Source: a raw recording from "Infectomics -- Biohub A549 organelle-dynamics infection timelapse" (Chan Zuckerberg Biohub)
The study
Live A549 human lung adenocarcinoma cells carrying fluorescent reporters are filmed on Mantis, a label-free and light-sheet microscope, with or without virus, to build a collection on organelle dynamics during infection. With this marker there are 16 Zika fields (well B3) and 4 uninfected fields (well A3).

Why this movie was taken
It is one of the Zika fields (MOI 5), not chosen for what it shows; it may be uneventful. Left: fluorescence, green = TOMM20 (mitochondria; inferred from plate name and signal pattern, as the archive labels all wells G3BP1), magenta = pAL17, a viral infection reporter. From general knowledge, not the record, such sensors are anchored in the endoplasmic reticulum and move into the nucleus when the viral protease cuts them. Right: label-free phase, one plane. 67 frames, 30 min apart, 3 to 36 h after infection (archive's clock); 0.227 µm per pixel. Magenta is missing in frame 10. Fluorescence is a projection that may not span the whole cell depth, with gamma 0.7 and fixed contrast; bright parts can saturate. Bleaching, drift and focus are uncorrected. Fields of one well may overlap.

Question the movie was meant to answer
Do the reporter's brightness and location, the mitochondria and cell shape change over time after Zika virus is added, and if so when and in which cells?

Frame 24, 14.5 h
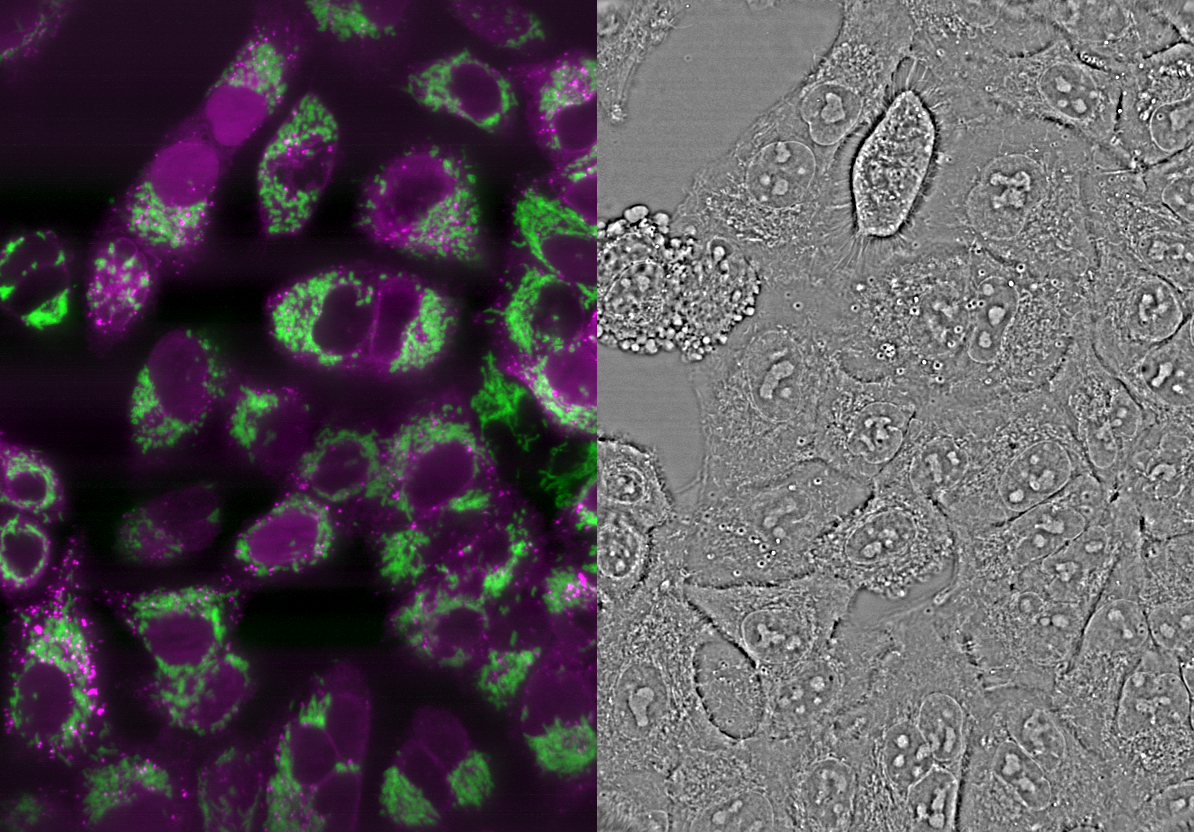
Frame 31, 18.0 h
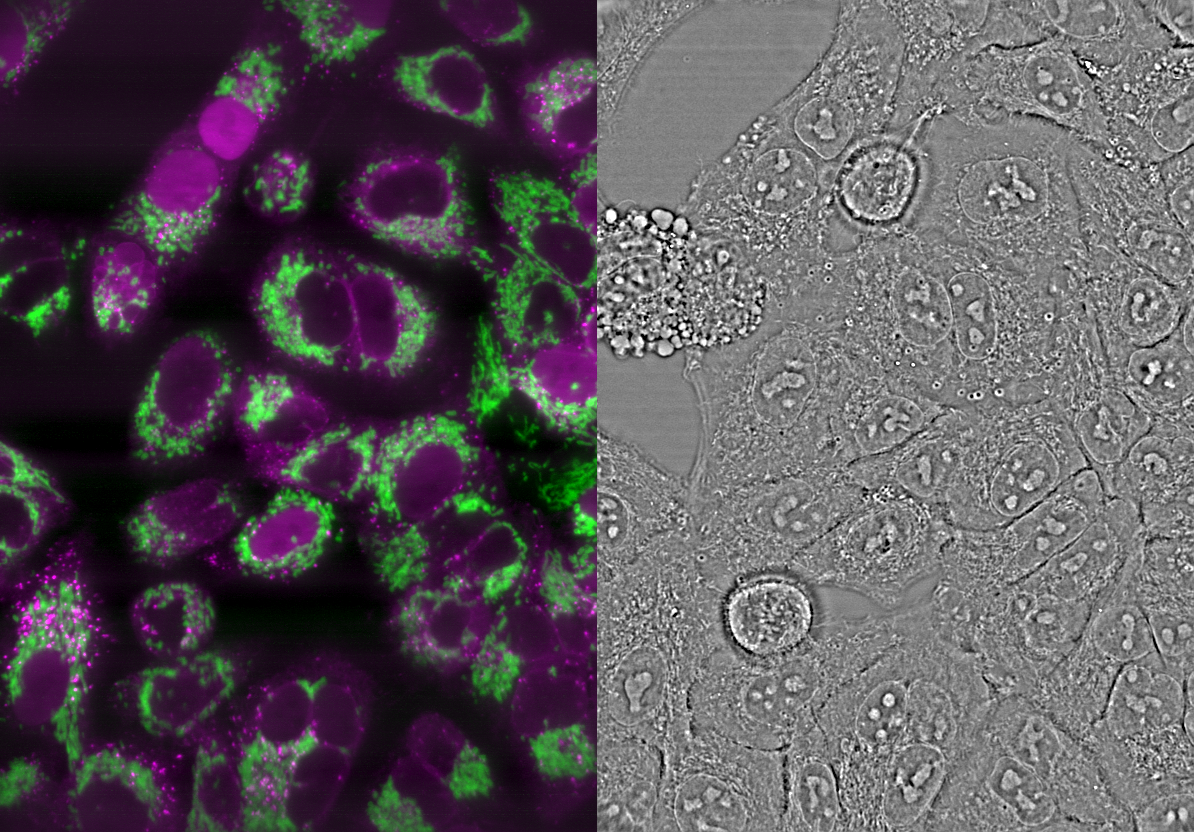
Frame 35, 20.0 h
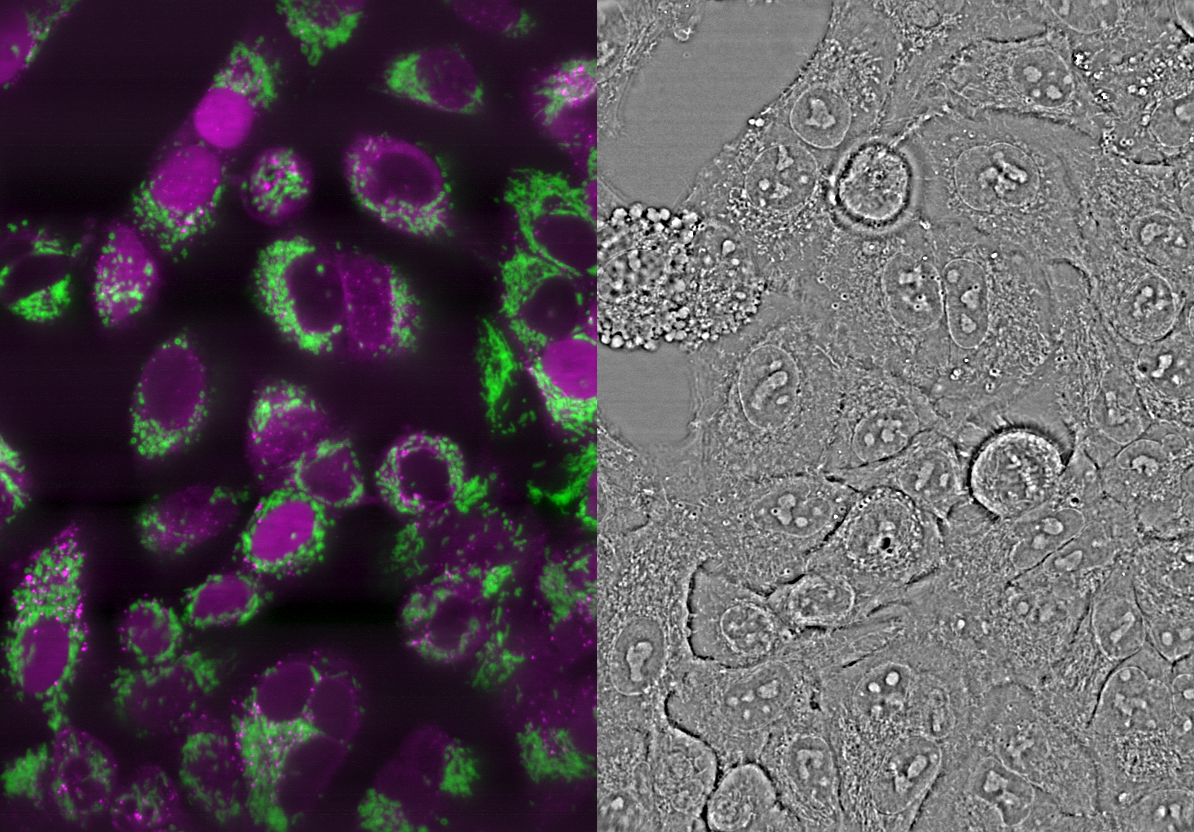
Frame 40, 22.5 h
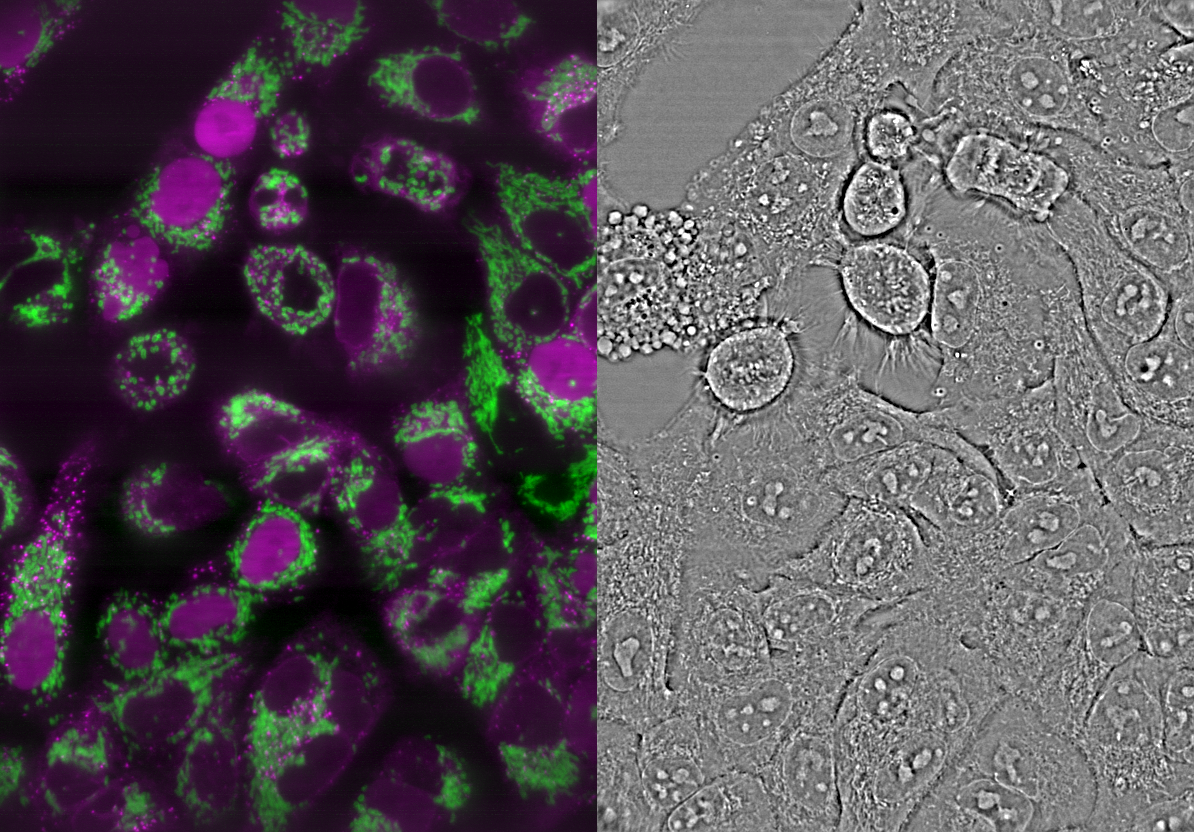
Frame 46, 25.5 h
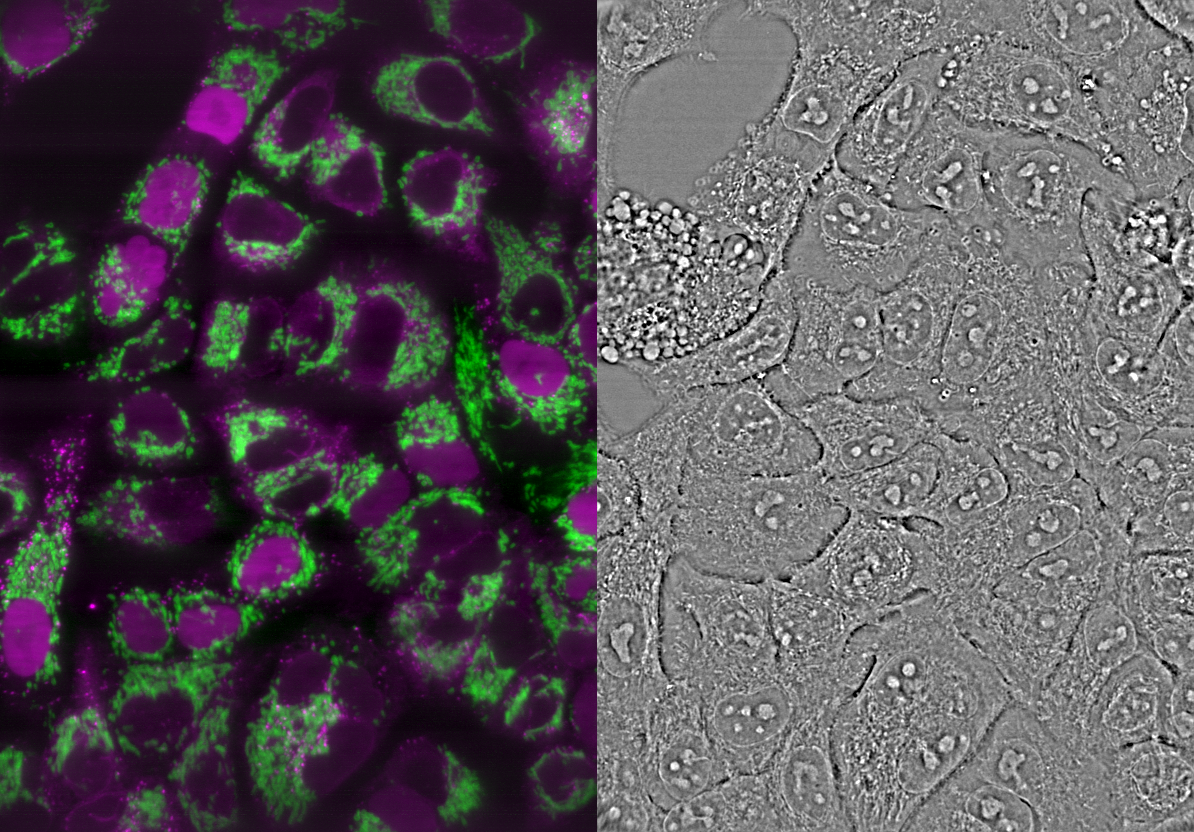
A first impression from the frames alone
Reporter activation is staggered over more than 20 h and incomplete despite MOI 5. Seen: the first nuclei brighten at 13 to 14 h, others at 16 to 20 h, more by 28 h, and about twenty stand out at 36 h while neighbours with visible cytoplasmic reporter stay dim. Established: if infectious particles are distributed at random and the titre applies to A549 cells, MOI 5 should leave under 1 percent of cells without virus. Inference: effective MOI may be much lower, innate responses may hold many cells below the protease threshold, or the dim cells carry a poorly cleavable or mislocalised reporter. The stagger may mix first-round and second-round infection.

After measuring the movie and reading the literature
Zika reporter activation is staggered and incomplete
After Zika virus is added, cells switch on the infection reporter at different times, from about 13 to 30 hours, and at 36 hours 62 of 190 nuclei counted in four fields of one well were still clearly off, much as published work with a similar reporter describes.

Cells in this Zika-infected field carry a sensor that, from general knowledge of such designs, sits in the endoplasmic reticulum and enters the nucleus when the viral protease cuts it. What decides why some cells stay dim, a stain for viral protein, a titre on these cells or an interferon-blocked arm, is not available here. The cause is therefore untested.

The observation itself holds. At 36 h, 20 of 45 nuclei in the main field were brighter than their surroundings (ratio above 1.3) and 23 were darker. Across four fields of the same well, 101 of 190 were active, 27 between and 62 dim; in two uninfected fields 0 of 74 were active, the highest ratio being 0.92. The dim share ranged from 16 to 51 %, so 'about half' describes only the main field. Onsets there ran from about 13 h to 25-30 h for the faintest, a spread of 15-17 h, not more than 20 h. They were read mostly by eye, since automatic tracks often failed at mitosis.

Could the images have produced this? The projection may not span the cell, and cytoplasm above or below a nucleus raises the ratio towards 1, while crowded neighbours lower it: 8 of 56 nuclei in one field were bright yet failed the cut. Two weak main-field nuclei pass only because their cytoplasm faded. These effects shift counts, but they do not give strongly nuclear signal, which no control nucleus shows. Still frames were not averaged, and all fields come from one well.

The interpretation is partly supported. If dim means uninfected, the dim fractions equal an effective multiplicity of about 0.7-1.8, well below 5. That rests on random hits and ignores division and death, and the spread between fields does not suit one random dose. I put low effective dose at about 50 %. Interferon restriction is plausible, as A549 respond to Zika through RIG-I. Sensor failure is less likely, as dim cells show ER reporter. Late onsets may be second-round or slow infection.

Sisters agreed in 7 of 7 pairs (chance 0.8 %). The pairs were picked by eye, some mothers may already have been turning on, and the four dim pairs alone are not significant (0.08). Neighbour agreement (p = 0.004) weakens to p = 0.10 once sisters are collapsed.

The archive has no paper. The nearest published work, PMC5850402, shows the same behaviour in A549 at MOI 10: first nuclear signal at 8-9.5 h, a rising fraction until 28 h, then a plateau with unlit cells. Single-cell sequencing in Huh7 found no uninfected cells late, which is a contrast. What is left as new is small: counts at MOI 5 and a hint of sister concordance.

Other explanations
1) Innate restriction by interferon: about 20 %. For: A549 make RIG-I-dependent IFN-beta on Zika infection (PMC7349056, opened); interferon restricts Zika over 100-fold in A549 (PMC7290589, abstract only). Against: NS3 was similar in wild-type and RIG-I-knockout cells at 24 h at the MOIs tested there. Untested here. 2) Sensor failure or too little sensor in infected cells: about 12 %. For: reporter level varies and TOMM20-only cells cannot report. Against: most dim cells in the main field have visible ER and rim reporter, and in a published A549 line nuclear reporter went with envelope staining (different construct). 3) Heritable or clonal difference in permissiveness: about 12 %. For: 7 of 7 sister pairs; neighbours agree 0.66 against 0.49 by permutation, p = 0.004. Against: 0.59 against 0.50, p = 0.10, once known sisters are collapsed (34 nuclei). 4) Slow first-round or second-round infection that would light up after 36 h: about 5 % as main cause of dim cells; it may explain late onsets, not separable here. 5) Imaging artefact: about 1 %, since 0 of 74 control nuclei pass.

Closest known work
Nearest, opened: PMC5850402, ZIKV-NLS-GFP protease reporter in A549, MOI 10, live imaging. Same: cell type, virus, reporter principle; single cells first show nuclear signal at 8-9.5 h, the fraction with nuclear GFP rises to 28 h then plateaus, mock is negative, non-translocated cells remain and are treated as uninfected. The text and caption of Fig. 4f,g suggest the curve is plotted; figure not viewed. Differs: MOI 10, clonal line, earlier onset, more than half of activated cells dead within 16 h, no sister comparison. Left as new here: MOI 5 counts and a suggestive sister concordance only. PMC9640912 (opened): FlavER, dengue MOI 10 in U2OS, translocation from about 8 h, half maximum about 14 h on average; other virus and cell. PMC5826272 (opened): single-cell RNA-seq in Huh7, virus-positive fraction rises with MOI and time, wide virus abundance; but no uninfected cells recovered late, unlike the reading here. PMC7349056 (opened): Zika and RIG-I/IFN in A549. PMC7290589 (not opened, abstract). PMC7039541 (activatable NS2B-NS3 reporter; tried, not in the open collection).

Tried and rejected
A smooth-plateau area metric gave no output and was replaced by an object count used for trend only. Automatic onset by sustained ratio >1.2 was rejected for about half the tracks: tracks merged or jumped at mitosis, and blurred early frames gave false crossings at 3-9 h. The ratio undercounts active nuclei in crowded fields. 'About half dim' was dropped as a general statement after counting all four fields. 'Nuclei brighten while cytoplasm empties' was checked: N rises in 17 of 20 tracks, two weak nuclei pass only because C falls, and C rises in three tracks, (50,38), (200,625) and (575,520). Spatial clustering was not independent of sister pairs. PMC7039541 could not be opened.

